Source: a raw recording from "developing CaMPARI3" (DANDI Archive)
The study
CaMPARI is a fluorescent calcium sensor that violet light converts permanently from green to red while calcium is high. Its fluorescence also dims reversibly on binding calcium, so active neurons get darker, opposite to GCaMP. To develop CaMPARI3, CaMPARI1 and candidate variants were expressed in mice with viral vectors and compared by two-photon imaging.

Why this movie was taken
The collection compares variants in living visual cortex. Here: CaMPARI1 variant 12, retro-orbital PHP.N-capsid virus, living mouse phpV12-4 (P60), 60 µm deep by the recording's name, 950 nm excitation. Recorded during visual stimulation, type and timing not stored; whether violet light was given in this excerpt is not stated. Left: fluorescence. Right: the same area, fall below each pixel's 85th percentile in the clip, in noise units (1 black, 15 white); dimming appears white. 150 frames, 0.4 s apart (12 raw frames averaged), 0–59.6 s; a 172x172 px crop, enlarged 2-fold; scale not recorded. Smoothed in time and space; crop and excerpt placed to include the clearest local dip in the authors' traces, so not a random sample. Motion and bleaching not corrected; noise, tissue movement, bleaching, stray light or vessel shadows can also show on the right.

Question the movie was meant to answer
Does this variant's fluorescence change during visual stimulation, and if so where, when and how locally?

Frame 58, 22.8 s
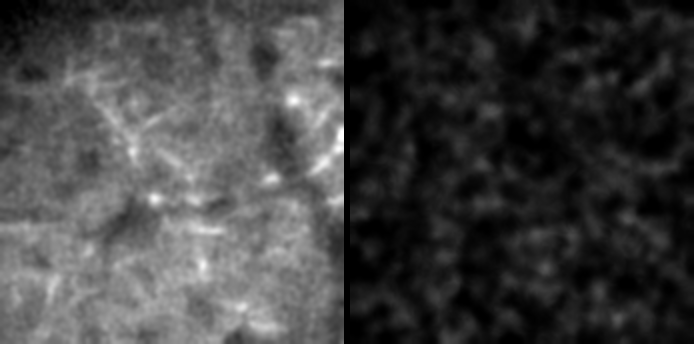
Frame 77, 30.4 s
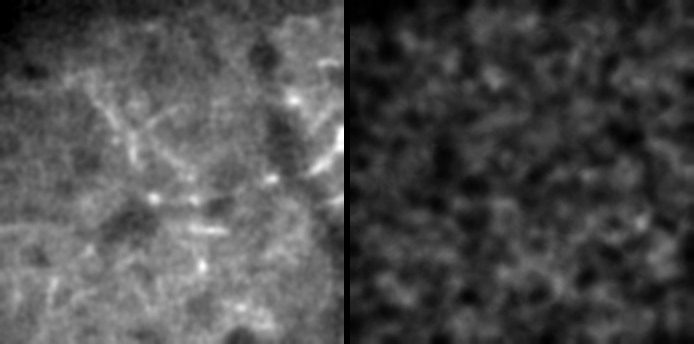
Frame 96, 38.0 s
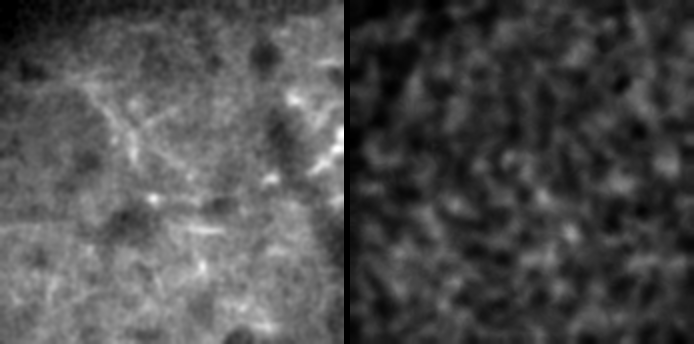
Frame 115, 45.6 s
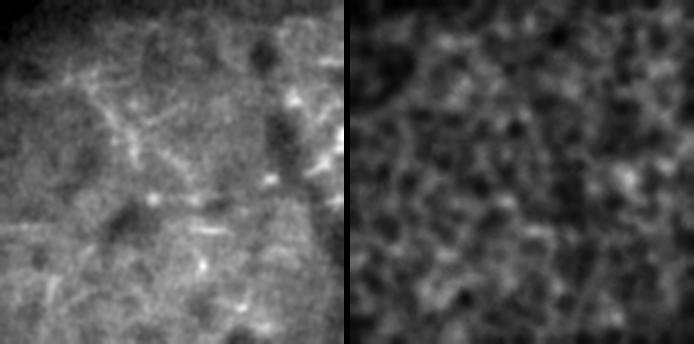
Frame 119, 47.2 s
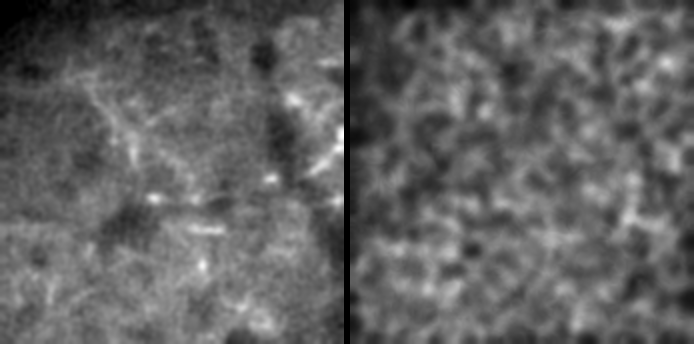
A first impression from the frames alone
Sawtooth common dimming: fast falls, slow partial recoveries, roughly every 9 s. From the notes' measurements: falls of about 2-3% begin near 18.0, 28.8, 37.6, 46.4 and 55.6 s, at intervals of 10.8, 8.8, 8.8 and 9.2 s, each followed by a slower partial rise. The map haze thickens in steps, for example between 45.6 and 47.2 s. Bleaching cannot reverse. Inference: a stimulus-locked neuropil response, slow vessel oscillation, or laser fluctuation could make this pattern; the asymmetry looks like a triggered response with slow decay, but the similar fractional fall in gaps leaves optical causes open.

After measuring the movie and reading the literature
Field-wide dips, but not every 9 seconds
In one mouse, a patch of visual cortex dimmed as a whole six times in a minute, by about 2-3% each time within 1.6 s and with slower partial recovery; calcium rising together in many nerve fibres is the likeliest but unproven cause, and the dips did not follow the 8-second beat seen in two of the five other recordings.

The cause of the main-movie dips is not shown. No stimulus log, laser record, red channel or full trace was available, and the dips have the same brightness profile as bleaching, as a laser or detector gain change would. What follows is the likeliest biology.

This sensor darkens when calcium rises. In the main movie the crop dims as a whole six times, each time by 1.9-2.9% in 1.2-1.6 s, then partly recovers more slowly. The asymmetry beats all 400 time-symmetric surrogates and does not depend on detrending. Symmetric smoothing could not create it. Bright processes, neuropil and dark gaps fall together without measurable lag; lateral drift is at most 0.2 px.

The claimed rhythm is weaker: 3 of 5 intervals are near 9 s, the others 13.6 and 10.8 s, and no period beats autocorrelated noise.

Other mice help. In phpV15-2 and phpV7-3 dips of the same shape recur every 8 s, steepest at 5.0 s of the cycle counted from recording start; 7 of 7 and 6 of 7 cycles show a fall. A related study used 4-s gratings with 4 or 8 s of grey, 40 trials, 30 Hz; forty 8-s cycles fill 9600 of these 9640 frames. I infer visual responses in those two mice. The brightness profile of their dips departs from bleaching, in opposite directions (2.16 v 1.25; 1.05 v 1.71), so gain alone does not explain them, though detector offset is unknown and crops were placed on dips.

The main mouse does not share that beat: 1 of 7 cycles falls at that phase (R 0.30, p 0.43). The same mouse at 120 um and phpV12-6 are also unlocked, and phpV12-3 is uncertain. Across all six movies the common phase is not significant.

Spontaneous, slow-wave-like neuropil calcium events are the best reading, about 50%. Triggered events on another clock remain possible (18%), as do gain change (17%), blood-volume change (9%) and z motion (5%). A crude vessel-area measure showed no zero-lag link but had no positive control, and one vessel reached |r| 0.32 at a lag.

The nearest known work reports coherent stimulus-independent V1 neuropil fluctuations under light anaesthesia (PMC5519560); in anaesthetised rats evoked and spontaneous calcium waves look alike (PMC5658067). Only the inverted sensor and a small contrast among mice are left as new. No paper for this dataset was found. The excerpt was chosen for a local dip, so rates are not representative. The first reader was right on shape, spread and caution about optical causes; the 9-s rhythm and stimulus locking are not supported in this movie.

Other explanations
1. Visually triggered falls on an offset or slower clock, or with refractory skips: about 18%. For: same waveform; 3 of 5 intervals 8.8-9.2 s; template reaches 0.55 at a free 3.0-s shift. Against: needs a different start or cycle despite the same recording length; intervals of 13.6 and 10.8 s. 
2. Laser power or detector gain: about 17%. For: main-movie event shares follow bleaching shares; slope spread 0.214 v noise 0.185, split-half r 0.21, event-map pair r 0.05; zero lag. Against: repeated fast-fall, slow-rise shape like the phase-locked falls of two other mice. Not excluded for the main movie. 
3. Haemodynamic absorption or vasomotion: about 9%. For: near 0.1 Hz, field-wide, 60 um deep. Against: falls end within 1.6 s; dark-area size in three gaps or vessels is unrelated to the signal at zero lag (r 0.03, -0.19, 0.02; chance limits 0.22-0.29), though the right vessel reaches |r| 0.32 at some lag within 2.4 s. This proxy had no positive control, and pial vessels above are out of view. 
4. z motion: about 5%. z was not measured; focus proxy r -0.36 is partly built in; xy shift is tiny. 
5. Display, splice or saturation: about 1%.

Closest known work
NEAREST: PMC5519560 (passages opened): mouse V1 neuropil, OGB and GCaMP6s, 0.7% isoflurane. Same: grating-driven neuropil and stimulus-independent neuropil fluctuations coherent over at least 200 um, stronger under light anaesthesia. Differs: positive indicators, no sawtooth, no CaMPARI. Left as new: only the inverted appearance with this CaMPARI1 variant and the locked/unlocked contrast between a few mice, the latter uncontrolled. 
PMC5658067 (passages opened): slow calcium waves in isoflurane-anaesthetised rats, 9-15 per min, all-or-none, refractory; evoked waves not distinguishable from spontaneous. Same: similar locked and unlocked waveforms. Differs: rat, fibre recording, somatosensory stimuli, about 5.5 v 10 s intervals. 
PMC9871923 (passages opened): CaMPARI1 in V1, negative somatic dF/F to gratings. Same sensor family, protocol and sign; differs in unit (cells) and delivery. 
PMC6202339 (passages opened): CaMPARI2, 950 nm, 4 s grating and 8 s blank; neuropil subtracted with r=0.6. 
PMC10570384 (passages opened): PHP.N virus, CaMPARI2 photoconversion; no dynamic neuropil trace in the passages. 
PMC11023696 and PMC7835516 (abstracts only): visually entrained vasomotion; burst-suppression calcium waves.

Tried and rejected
Strict 9-s rhythm: not supported. One 8-s phase shared by all six movies: not significant (resultant 0.44, p about 0.32); locked in two. Travelling wave: no lag resolved. Repeatable spatial pattern in main falls: pair r 0.05, split-half 0.21, not above noise. Added stray light: main dF scales with F (slope -0.0276, x-intercept 66; bleaching 92), so disfavoured. Separating calcium from gain by the main spatial profile: failed, because events share the bleaching profile. Vessel proxy: no zero-lag link, insensitive. Fall counts depend on the detection window: 5 main falls give R 0.47, 7 give R 0.30; both unlocked. A check failed on a code error and was rerun as a check.

